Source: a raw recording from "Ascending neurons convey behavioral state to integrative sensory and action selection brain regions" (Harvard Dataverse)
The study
The authors screened Drosophila driver lines that label small sets of ascending neurons, which project from the ventral nerve cord to the brain, imaging their axons in the neck connective while the tethered fly behaved on a ball.

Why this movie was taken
It is a short excerpt from the representative video of one of 50 lines; different lines label different neurons and are not controls for each other. Adult female, R69H10-Gal4 driving OpGCaMP6f and tdTomato. Top: side camera, fly facing right. Bottom: simultaneous two-photon cross-section of the axons; cyan is OpGCaMP6f (calcium), red is tdTomato (activity-independent), whitish where both are bright. White outlines and magenta numbers (0, 1, 2) are the authors' burned-in ROI marks and can hide axon parts. About 0.16 µm/pixel horizontally. 300 frames at 30 frames/s, 0 to 9.97 s, taken from seconds 65-75 of a compressed 150 s video; the window was picked automatically from fluorescence traces. The two-photon image updates only about 4.3 times/s; speckle is noise, and this is not dF/F. Black margins are probably padding or motion correction. No CO2 puff is recorded.

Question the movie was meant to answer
Does calcium signal in these axons vary with what the fly is doing, and if so, with which behaviours?

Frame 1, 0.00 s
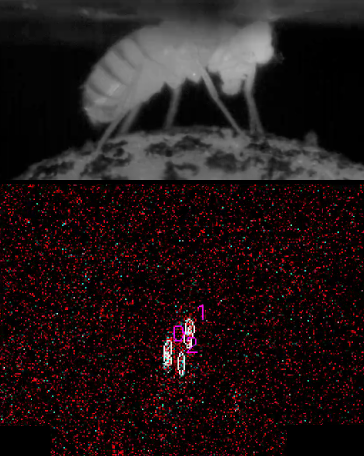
Ascending neurons carry information from the ventral nerve cord, the fly's equivalent of a spinal cord, up to the brain. Their cell bodies and dendrites lie among the circuits that move the legs and abdomen and receive sensory input from them, so their axons can tell the brain what the body is doing. Here a few such axons, labelled by R69H10-Gal4, are cut in cross-section in the neck connective. When an axon fires, calcium enters through voltage-gated channels and OpGCaMP6f brightens, then fades over some hundreds of milliseconds; tdTomato does not respond to calcium, so it helps separate activity from axon movement. The tethered fly can walk, groom or rest on the ball, and the experiment asks which of these actions, if any, the axons follow.

The fly now appears to be standing: its visible legs reach down to the ball, none is raised to groom, and the proboscis is not clearly extended, though one frame cannot rule out a step in progress. The left-hand and upper right-hand axon groups are well labelled, with tdTomato and OpGCaMP6f both far above background, so these axons already hold a visible baseline; the lower right-hand group is much fainter. A baseline this bright can come from strong expression, resting calcium or steady firing, so only a change relative to tdTomato would report a new response.

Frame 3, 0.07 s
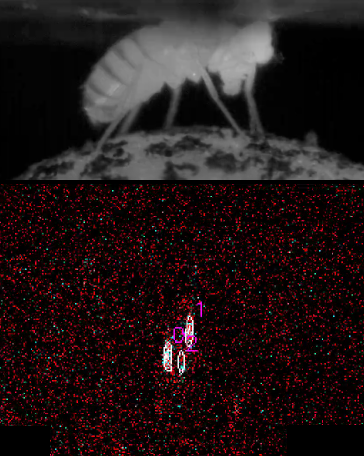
The fly holds its stance. The leg tips and the ball beneath them stay put for 67 ms, long enough for much of a leg swing in a walking fly (typically some 30-50 ms), so the earlier possibility of a step in progress becomes less likely. Motor neurons are probably keeping a steady postural tone, while leg proprioceptors report load and joint angle to the ventral nerve cord without the rhythmic changes of stepping.

The axons show no clear calcium event. One new two-photon image arrived in this interval; OpGCaMP6f relative to tdTomato is almost unchanged in the two bright groups, and the outlines were redrawn, so small differences within them mean little. An unchanged level during standing is compatible with neurons driven by movement, but one fresh image gives no measure of how much the signal scatters from scan to scan.

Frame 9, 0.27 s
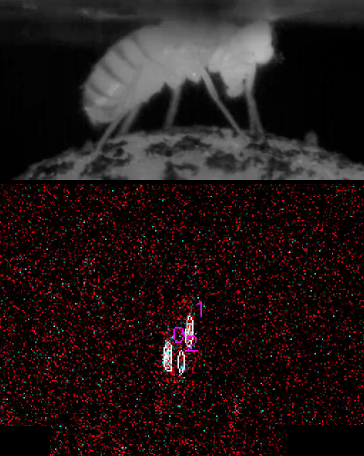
The fly keeps standing: its visible leg tips hold the same points on the ball for a further 200 ms, and the ball's pattern does not turn. Over that time a walking fly would usually complete one or more steps, so standing is now well supported. Slow, sustained motor neuron output probably holds the leg joints against load. The one possible movement is at the mouthparts, where the tip of the proboscis seems to drop very slightly and look narrower beneath the head. That could be a small contraction of proboscis muscles, driven by motor neurons in the brain rather than the ventral nerve cord, but it is far short of a full extension and needs later frames to confirm it.

The axons cannot be judged over this interval, because the same two-photon image is repeated throughout. Any calcium response accompanying the mouthpart shift would only appear in the next scan.

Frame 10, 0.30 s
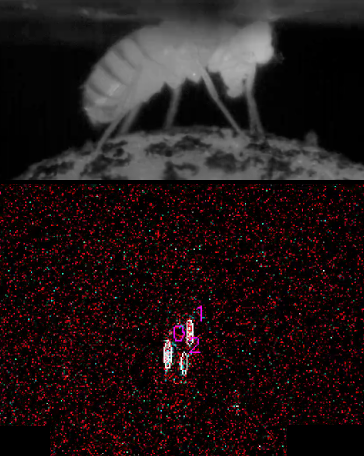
The axons still show no clear calcium rise while the fly stands. This is the first fresh two-photon image since 0.07 s. OpGCaMP6f relative to tdTomato is a little higher in the left-hand group and a little lower in the upper right-hand group, opposite small shifts that look like detection noise rather than a shared response to standing. A sustained burst of firing should have built up calcium across two scans, although a very small transient could have faded in about 230 ms.

The legs keep their footholds and the proboscis has moved no further, so the possible mouthpart shift has not developed into an extension. The new scan followed it closely and shows no obvious response, but so slight a movement might recruit these neurons weakly or not at all. Because both bright groups are well labelled, a strong response should be detectable; a modest one could still hide in the scan-to-scan scatter. Unchanged calcium during standing remains the simplest reading, and a real movement is needed to test these axons.

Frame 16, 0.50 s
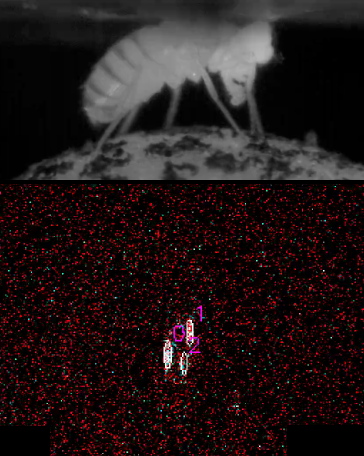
The fly is starting to extend its proboscis while its legs stay still. The tip creeps downward at first, then a dark gap opens between the mouthparts and the head from about 0.43 s, and the tip drops fastest just before 0.50 s. The gap suggests that the rostrum, the proboscis's basal segment, is swinging away from the head. In other work, motor neurons in the brain's subesophageal zone drive this movement, so it is probably a central command to the head muscles alone. No food is visible, so the extension may be spontaneous. The slight drop noted at 0.27 s now looks like its possible onset, although the movement is still partial.

The legs keep their footholds and the ball does not turn, which separates this movement from walking. Ascending neurons could still carry related signals, since some in this screen were reported to follow proboscis extension. The axons cannot yet be judged because the two-photon image has not refreshed since 0.30 s; the next scan is the first real test.

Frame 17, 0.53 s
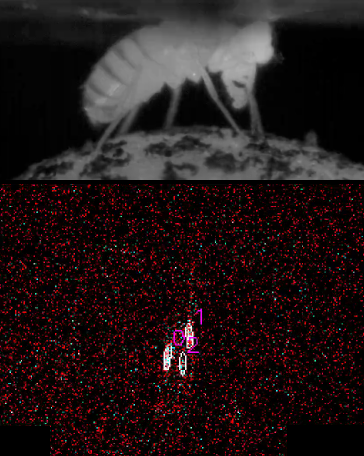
The fly carries its proboscis extension further: the tip drops again and the dark gap below the head opens wider, so the rostrum is probably still swinging out under continuing motor neuron drive from the brain. The legs stay planted and the ball does not turn, so the ventral nerve cord's leg circuits still show no sign of stepping.

The axons give their first fresh scan since the gap opened, and they show no clear calcium rise. OpGCaMP6f relative to tdTomato is slightly higher than before in both bright groups, but the step is small and the outlines have been redrawn, so a single scan cannot separate it from noise. This argues against a strong response at the onset of extension, but does not exclude a later one: the fastest movement began only tens of milliseconds ago, and calcium and the indicator need time to rise. Neurons that follow sustained extension, or feedback from it, might brighten only in the next scan or two.

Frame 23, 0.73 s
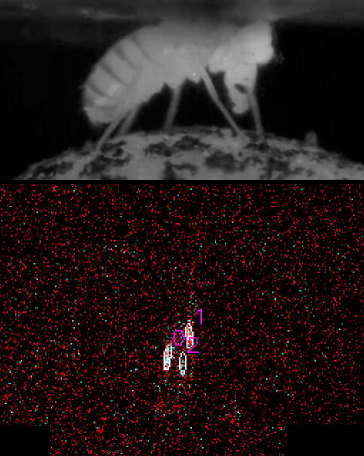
The fly extends its proboscis a little further, then seems to hold it. The tip keeps dropping until about 0.63 s, then stays nearly level to 0.73 s with the gap beneath the head still open. The rostrum has probably reached a temporary stop, with motor neurons in the brain now sustaining muscle tension rather than driving more movement. The extension still looks incomplete, so this may be a pause before either further extension or retraction.

The ball does not turn and most legs keep their footholds, so the fly is not walking. The foreleg region beside the proboscis becomes narrower, perhaps because one foreleg shifts slightly behind the other. Leg circuits may therefore not be completely still, although overlap makes this uncertain.

The axons cannot be compared with this hold because the two-photon image is unchanged since 0.53 s. The next scan should show whether calcium builds up during maintained extension.

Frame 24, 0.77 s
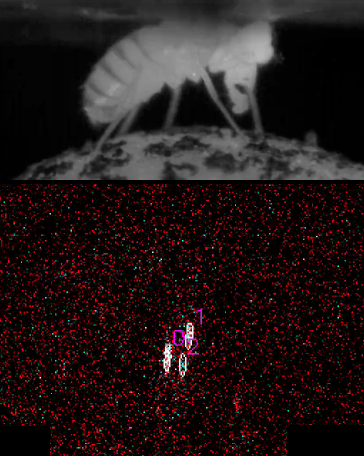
The axons show no strong response while the fly holds its partly extended proboscis. In this first fresh scan since 0.53 s, OpGCaMP6f relative to tdTomato falls back in the left-hand group, so its small excess at 0.53 s was probably noise. It edges up in the upper right-hand group, by no more than a single scan's uncertainty, and stays low in the faint lower right-hand group.

The gap below the head opened more than 300 ms ago, and GCaMP6f-type indicators usually report a burst of spikes within about 100-200 ms. Slow indicator kinetics are therefore a less likely reason for the missing response. The extension is probably being sustained by motor neurons in the brain without strongly recruiting these ascending neurons. Weak firing could still be lost in the noise, and a response tied to full extension or retraction remains untested.

The proboscis tip and legs do not visibly move over these 33 ms, and the ball stays still. The possible foreleg shift has not grown into a step or grooming movement, so the axons' response to leg movement also remains untested.

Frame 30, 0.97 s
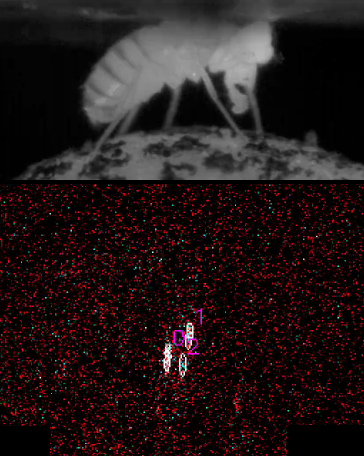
The fly keeps its proboscis partly extended and its legs planted: the gap beneath the head stays open, the tip does not visibly move, and the ball does not turn for another 200 ms. The proboscis has now been nearly level since about 0.63 s, so this looks more like a maintained posture than a brief stop before further extension. Motor neurons in the brain are probably sustaining tension in the rostrum muscles, although passive stiffness of the joint could help hold it. The foreleg beside the proboscis also stays in place, so the possible shift noted at 0.73 s did not begin a step or grooming movement.

The axons cannot be judged here, because the two-photon image is the same one as at 0.77 s. Their unchanged appearance is therefore not further evidence of quiet; the next scan will test whether a longer hold recruits them.

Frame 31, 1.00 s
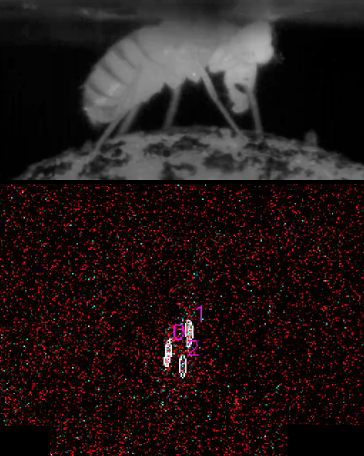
The axons still show no calcium build-up as the fly holds its proboscis partly extended. This is the first fresh scan since 0.77 s. OpGCaMP6f relative to tdTomato is essentially unchanged in the left-hand and upper right-hand groups, and the faint lower right-hand group is no brighter.

The gap below the head opened about 570 ms ago and the tip has been nearly level for some 370 ms. Neurons that fired steadily through this posture should have accumulated calcium over successive scans, so a strong, sustained response to partial extension is now unlikely. Weak firing, or a steady rate unchanged since before the extension, could still go unnoticed.

The proboscis, legs and ball do not visibly move over these 33 ms. Motor neurons in the brain are probably maintaining the hold, while retraction, full extension and leg movement remain untested.

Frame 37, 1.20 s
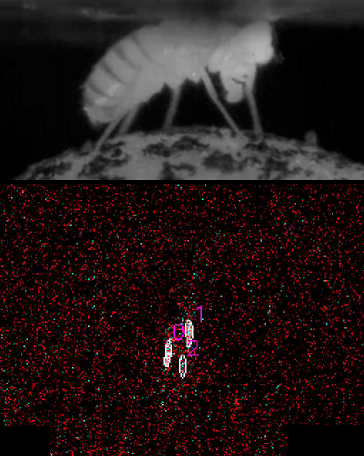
The fly is now retracting its proboscis. The tip stays down until about 1.07 s, then rises steadily to 1.20 s as the gap beneath the head closes to a thin slit. The rostrum is probably folding back as its extensor motor neurons in the brain fall silent and retractor muscles take over, with joint elasticity possibly helping. The hold therefore lasted about 440 ms and ended without full extension. With no food visible, this fits a brief, spontaneous extension rather than the start of feeding, although the slit shows that retraction is not yet complete.

The legs keep their footholds and the ball does not turn, so the movement remains confined to the mouthparts.

The axons cannot yet be tested against retraction, because the two-photon image is still the one from 1.00 s, taken before the proboscis began to fold. The next scan will be the first to show whether retraction, or sensory feedback from it, recruits them.

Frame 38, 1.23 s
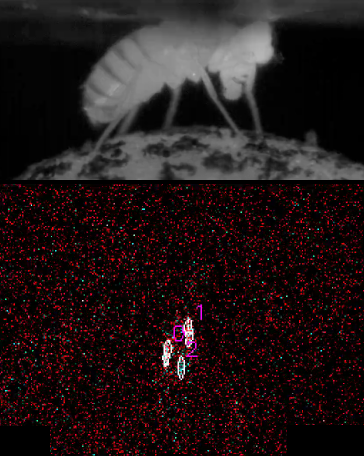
The fly carries on folding its proboscis: the tip rises again and the slit beneath the head shrinks to a small notch, leaving it a little over halfway back to its resting height. Retractor muscles, probably helped by joint elasticity, seem to be bringing the rostrum back. The legs keep their footholds and the ball does not turn, so the ventral nerve cord's leg circuits still show no stepping.

The axons give their first fresh scan since retraction began and show no clear calcium rise. The two brightly labelled groups are unchanged relative to tdTomato. The faint lower right-hand group contains more OpGCaMP6f than in the last scan. That could be the start of a weak response, but this group is so dim that a few photons change it, and the outlines were redrawn, so noise is the safer reading. Retraction began only about 160 ms ago, leaving little time for calcium to accumulate. If these axons follow retraction or feedback from it, the lower right-hand group should brighten further in the next scan.

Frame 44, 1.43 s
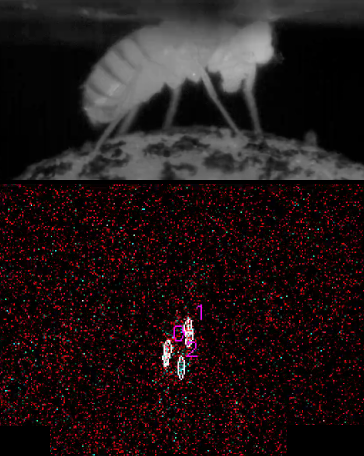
The fly brings its proboscis back close to its starting posture. The tip keeps rising until about 1.33 s, then only creeps upward, while the gap under the head closes and leaves just a small dark cleft beside the foreleg. The slowing probably means the rostrum is nearing its resting stop, where retractor muscle tone and joint elasticity can hold it folded. The main fold took roughly 270 ms from about 1.07 s.

The legs keep their footholds and the ball does not turn. The upper foreleg beside the mouthparts looks slightly broader, perhaps as the earlier narrowing reverses, but overlap with the other foreleg makes this uncertain.

The axons give no new evidence because the two-photon image is still the one from 1.23 s. The next scan should show whether the extra OpGCaMP6f in the lower right-hand group grows after retraction or was noise.

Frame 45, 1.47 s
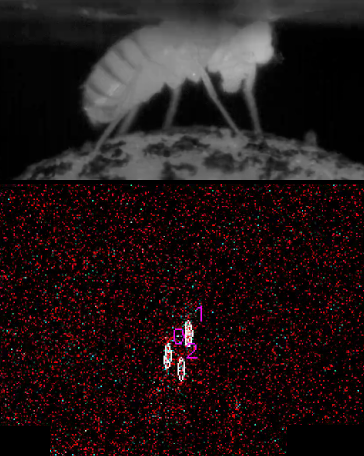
The axons show no response to the proboscis's return. This first fresh scan since 1.23 s should have caught any calcium build-up from retraction, which began about 400 ms ago and largely finished by 1.33 s. Instead, the lower right-hand group has lost its extra OpGCaMP6f, so the increase at 1.23 s was probably detection noise, although a weak transient could have faded between scans. The left-hand group dips a little and the upper right-hand group holds its level relative to tdTomato.

The fly has now made one whole cycle of partial extension, hold and retraction without a clear response in any outlined group. The simplest reading is that the brain's proboscis motor circuits ran this movement without strongly recruiting these ascending neurons. Weak firing could be missed, and a full extension might still engage them.

The mouthparts, legs and ball do not visibly move over these 33 ms, so the fly is standing again and leg movement remains untested.

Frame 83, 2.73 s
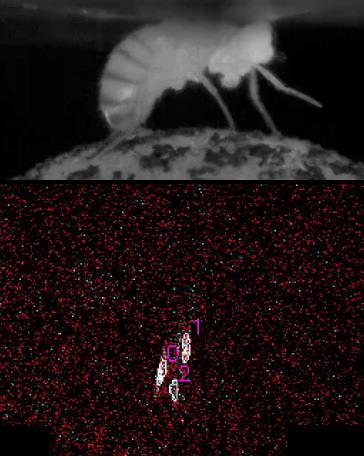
The fly breaks its stance and turns on the spot. Legs and ball hold still through 2.17 s, a foreleg reaches forward by 2.27 s, and the ball begins to spin. The near surface of the ball moves rearward until about 2.43 s and then forward, while a fibre on its far edge goes the opposite way, so the ball rotates mainly about a vertical axis: the fly turns away from the camera side, then towards it, with only a little forward travel. Leg motor circuits in the ventral nerve cord have probably switched from postural tone to rhythmic stepping, with the two sides driven in opposite directions, perhaps on a descending steering command. A hind leg kicks up behind the abdomen at 2.40 and 2.70 s, and the abdomen curls downward toward the ball, so abdominal muscles are active too.

This is the first real test of leg movement. The axons shift and tilt most in the scan shown at 2.53 s, soon after turning starts, probably because body movement pulls on the neck connective. OpGCaMP6f relative to tdTomato stays within its standing range in all three groups some 200-400 ms into movement, so turning does not strongly recruit these axons; a weak response remains possible.

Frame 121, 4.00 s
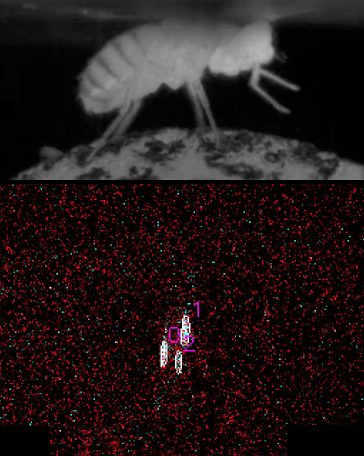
The fly turns, stops, and begins to rub or wave its forelegs together. It keeps turning towards the camera side until about 3.0 s and turns back the other way from about 3.3 s, with a hind leg kicked up behind at 3.40 s. By 3.53 s the ball has almost stopped, and from 3.63 s the middle and hind legs stay planted while both forelegs leave the ball. The forelegs then swing against each other, apart at 3.77 s, together at 3.83 to 3.87 s and apart again at 3.97 s. This fits foreleg rubbing, in which other work finds the legs move in opposition at about 5-7 Hz [PMC8694699], although a side view cannot prove that they touch. Ventral nerve cord circuits have probably replaced stepping with stance in the four rear legs and a separate rhythm in the forelegs. The abdomen also uncurls as its flexor muscles relax.

The axons return to a more upright arrangement as the body straightens. During turning, OpGCaMP6f relative to tdTomato showed no sustained rise. In the scan at 3.80 s it is higher in the upper right-hand group, about 0.98 against roughly 0.7 during standing and turning, and slightly higher in the left-hand group. The 4.00 s image repeats that scan, so a response to foreleg movement needs the next one.

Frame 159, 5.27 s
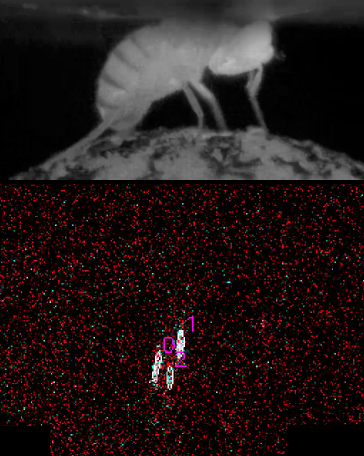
The fly carries on its foreleg strokes, then resumes turning. The forelegs come together at 4.03, 4.20, 4.27, 4.33 and 4.43 s and part between, repeated out-of-phase strokes that make foreleg rubbing the likeliest reading. The middle and hind legs start stepping and the ball starts spinning from about 4.33 s while both forelegs are still in the air, so the ventral nerve cord can briefly run foreleg strokes and rear-leg stepping together. The forelegs return to the stepping rhythm from about 4.6 s. The fly then swings its heading back and forth, reversing every 200-300 ms, and curls its abdomen strongly by 5.27 s, presumably through its ventral muscles.

The axons tilt most at 4.83 s, during a fast turn and before the abdomen is fully curled, so leg or thorax movement probably strains the connective more than abdominal bending does. In the upper right-hand group, OpGCaMP6f relative to tdTomato stays raised at 4.03 s, falls to its standing level by 4.50 s as the strokes give way to stepping, then climbs again by 5.20 s while tdTomato changes little. The left-hand group is high at 4.27 s and also dips at 4.50 s. A weak response to foreleg rubbing is possible, but it rests on a few noisy scans; the later climb may go with renewed stepping or abdominal curling.

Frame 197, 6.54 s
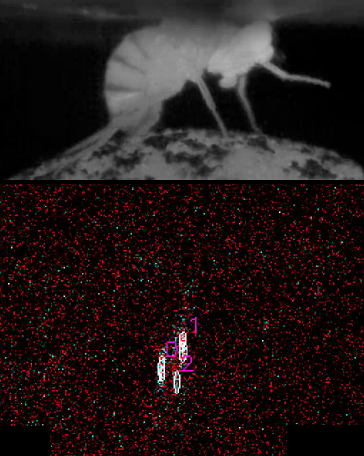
The fly keeps turning back and forth with its abdomen curled, adding slow forward travel. It turns away from the camera side near 5.50 s, barely turns between 5.70 and 5.83 s, turns away again near 6.05 s and towards the camera from about 6.20 to 6.37 s, while a foreleg swings forward repeatedly. One hind leg lifts backward off the ball at 5.90 s, comes down, and lifts again at 6.10 s, so these are probably repeated high swings rather than one kick. Ventral nerve cord leg circuits are stepping, but with quickly changing left-right bias, perhaps under descending steering commands. The rounded bulge that shows beneath the head at 6.54 s matches the outline of the folded proboscis while the fly stood, so it is probably the mouthparts coming back into view, not a leg base.

The axons of the upper right-hand group hold their highest average OpGCaMP6f of the movie so far, about 0.9 to 1.0 relative to tdTomato from 5.43 to 6.13 s, before easing to about 0.8 by 6.37 s. The left-hand and lower right-hand groups show no matching sustained rise. Calcium has probably increased modestly in this one group, but its narrow outlines blur the measurement, and neither turning nor abdominal bending can be singled out as the cause. A faint haze above this group carries both markers and was already there during standing, so it is not a new response.

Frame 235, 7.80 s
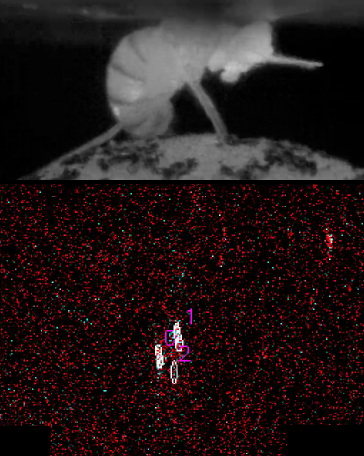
The fly pauses between turns with its abdomen curled. The outstretched foreleg is down by 6.60 s and the legs nearly stop moving the ball from 6.80 to 6.93 s. The fly then turns strongly towards the camera side until about 7.27 s, with a hind leg kicked out backward at 7.07 and 7.27 s. It drifts slowly the other way until 7.73 s, and a foreleg reaches straight forward at 7.80 s. Ventral nerve cord leg circuits are thus stopping and restarting rather than running a steady gait. The abdominal tip is tucked further under the body by 7.80 s, probably through stronger ventral muscle contraction. The bulge beneath the head stays in place while different legs swing past it, as the folded proboscis would, and there is no clear extension.

The axons show no further rise. In the upper right-hand group, OpGCaMP6f relative to tdTomato stays between about 0.77 and 0.91, still above its standing average of 0.7, and the other two groups show no trend. Because it holds a similar level through pause and fast turn, this group does not seem to follow individual steps. A spot bright in both tdTomato and OpGCaMP6f appears far from the outlined axons at 7.80 s; movement probably brought another structure into the imaging plane, so it does not indicate calcium entry.

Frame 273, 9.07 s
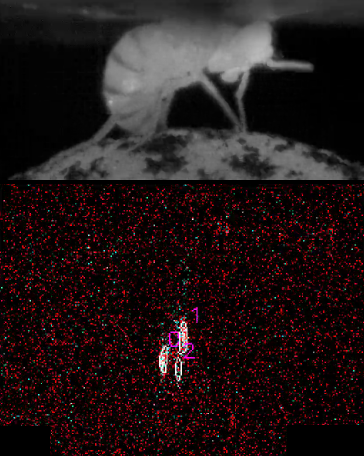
The fly stops, then makes its longest turn with its abdomen still curled. The forelegs are down by 7.90 s and a hind leg kicks back at 7.93 s. From 8.00 to 8.40 s the forelegs stay planted and bent; the near surface of the ball creeps forward until about 8.27 s, a slow turn towards the camera side, and then stands still. At 8.43 s a foreleg swings forward, a hind leg lifts at 8.47 s, and the fly turns away from the camera side without reversing until 9.07 s. A foreleg reaches forward several separate times in that bout, coming down in between, so these are repeated swings rather than one held reach. Leg circuits in the ventral nerve cord have probably moved from bracing to sustained asymmetric stepping.

The axons do not follow this contrast. OpGCaMP6f relative to tdTomato in the upper right-hand group is as high in the near-stationary scan at 8.23 s as in any scan of the movie and is low at 8.93 s during fast turning, so a response graded with leg speed gains no support. The other groups also lack a consistent change. The distant doubly labelled spot vanishes, returns displaced, and vanishes again, which supports a structure moving through the imaging plane rather than calcium entry.

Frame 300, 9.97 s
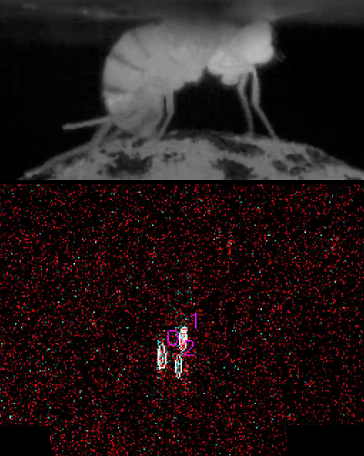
The fly ends the excerpt swinging its heading from side to side, with slow forward travel and its abdomen still curled. The ball reverses its spin every 100-200 ms from 9.17 to 9.67 s, while a foreleg swings forward at 9.43 and 9.87 s. A hind leg lifts backward off the ball at 9.17, 9.50, 9.63 and 9.97 s, between footholds. This recurrence suits repeated high swings better than a single kick. The curled abdomen might exaggerate them, but the same leg movement also occurred at 2.40 and 3.40 s, when the abdomen was less tightly curled. Leg circuits in the ventral nerve cord are probably switching left-right bias quickly, perhaps under steering commands from the brain.

The axons shift together at 9.20 s and spread again by 9.67 s, probably under movement strain. Across these ten seconds the left-hand and lower right-hand groups show no lasting change. The upper right-hand group averages about 0.70 OpGCaMP6f relative to tdTomato during standing, proboscis extension and the first turns, and about 0.86 from the start of foreleg rubbing onward, while its tdTomato stays steady. That modest rise does not track turning speed or direction from scan to scan, so it may reflect a slow change of state, foreleg rubbing followed by abdominal bending, or drift. Full proboscis extension was not tested.

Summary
Ascending neurons carry information about body state from the ventral nerve cord to the brain. Firing lets calcium into their axons and brightens OpGCaMP6f, while tdTomato does not report activity. The fly first stood with its legs planted. It partly extended its proboscis from about 0.43 s, held it from about 0.63 to 1.07 s and largely folded it by 1.33 s, probably under motor neurons in the brain. At about 2.2 s its leg circuits left postural support and it began to step, mostly turning back and forth on the spot. By 3.6 s it had stopped and lifted both forelegs, which swung against each other repeatedly until about 4.5 s, probably foreleg rubbing. It turned again from about 4.35 s, with short pauses, to the end. Its abdomen curled during the first turns, relaxed by 4.00 s, then curled strongly by 5.27 s and stayed so. Two axon groups were bright in both markers throughout and the third was faint. The axons shifted with body movement, most at 2.53 and 4.83 s. Only the upper right-hand group changed, with OpGCaMP6f about a fifth higher relative to tdTomato after 3.8 s than before.

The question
The movie answers only partly. OpGCaMP6f relative to tdTomato showed no clear response to proboscis extension (0.53 s), hold (1.00 s) or retraction (1.23 and 1.47 s), or to the first bout of turning (2.3 to 3.4 s). In the upper right-hand group it averaged about 0.70 up to 3.6 s and about 0.86 from 3.8 s on, with tdTomato steady. It was high during foreleg rubbing (3.80 and 4.03 s), back to baseline at 4.50 s and high again as the fly turned with its abdomen curled (4.97 to 6.13 s). The other two groups showed no lasting change. So one axon group may carry a weak signal related to foreleg rubbing, abdominal posture or a slower behavioural state, but not to turning speed or direction. The evidence is limited: single scans scatter almost as much as the change, scans come only about every 230 ms, the outlines mix with the signal, the comparison was chosen after seeing the data, and each behaviour occurred once or twice. Full proboscis extension was not tested.

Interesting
1. The fly extended its proboscis partway, held it for about 440 ms and folded it with no food visible and its legs still (0.43 to 1.33 s). This could be a spontaneous brain motor program separable from leg control. I am confident of the movement, less so of its cause. Proboscis motor neuron imaging, with hunger varied, would test it.

2. The fly started its middle and hind legs stepping at about 4.35 s while its forelegs were still making rubbing-like strokes in the air. Foreleg and rear-leg rhythms may overlap briefly when one behaviour replaces another. The overlap is clear; that the strokes are true rubbing is likely but not proven from one side. Multi-view leg tracking over many transitions would test it.

3. OpGCaMP6f in the upper right-hand axon group rose modestly from about 3.8 s while its neighbours did not. It may follow foreleg rubbing and abdominal bending, or be slow drift; confidence is low. Averaging dF/F over many bouts of rubbing, turning and abdominal curling from the full trial, with tdTomato as control, would separate these.

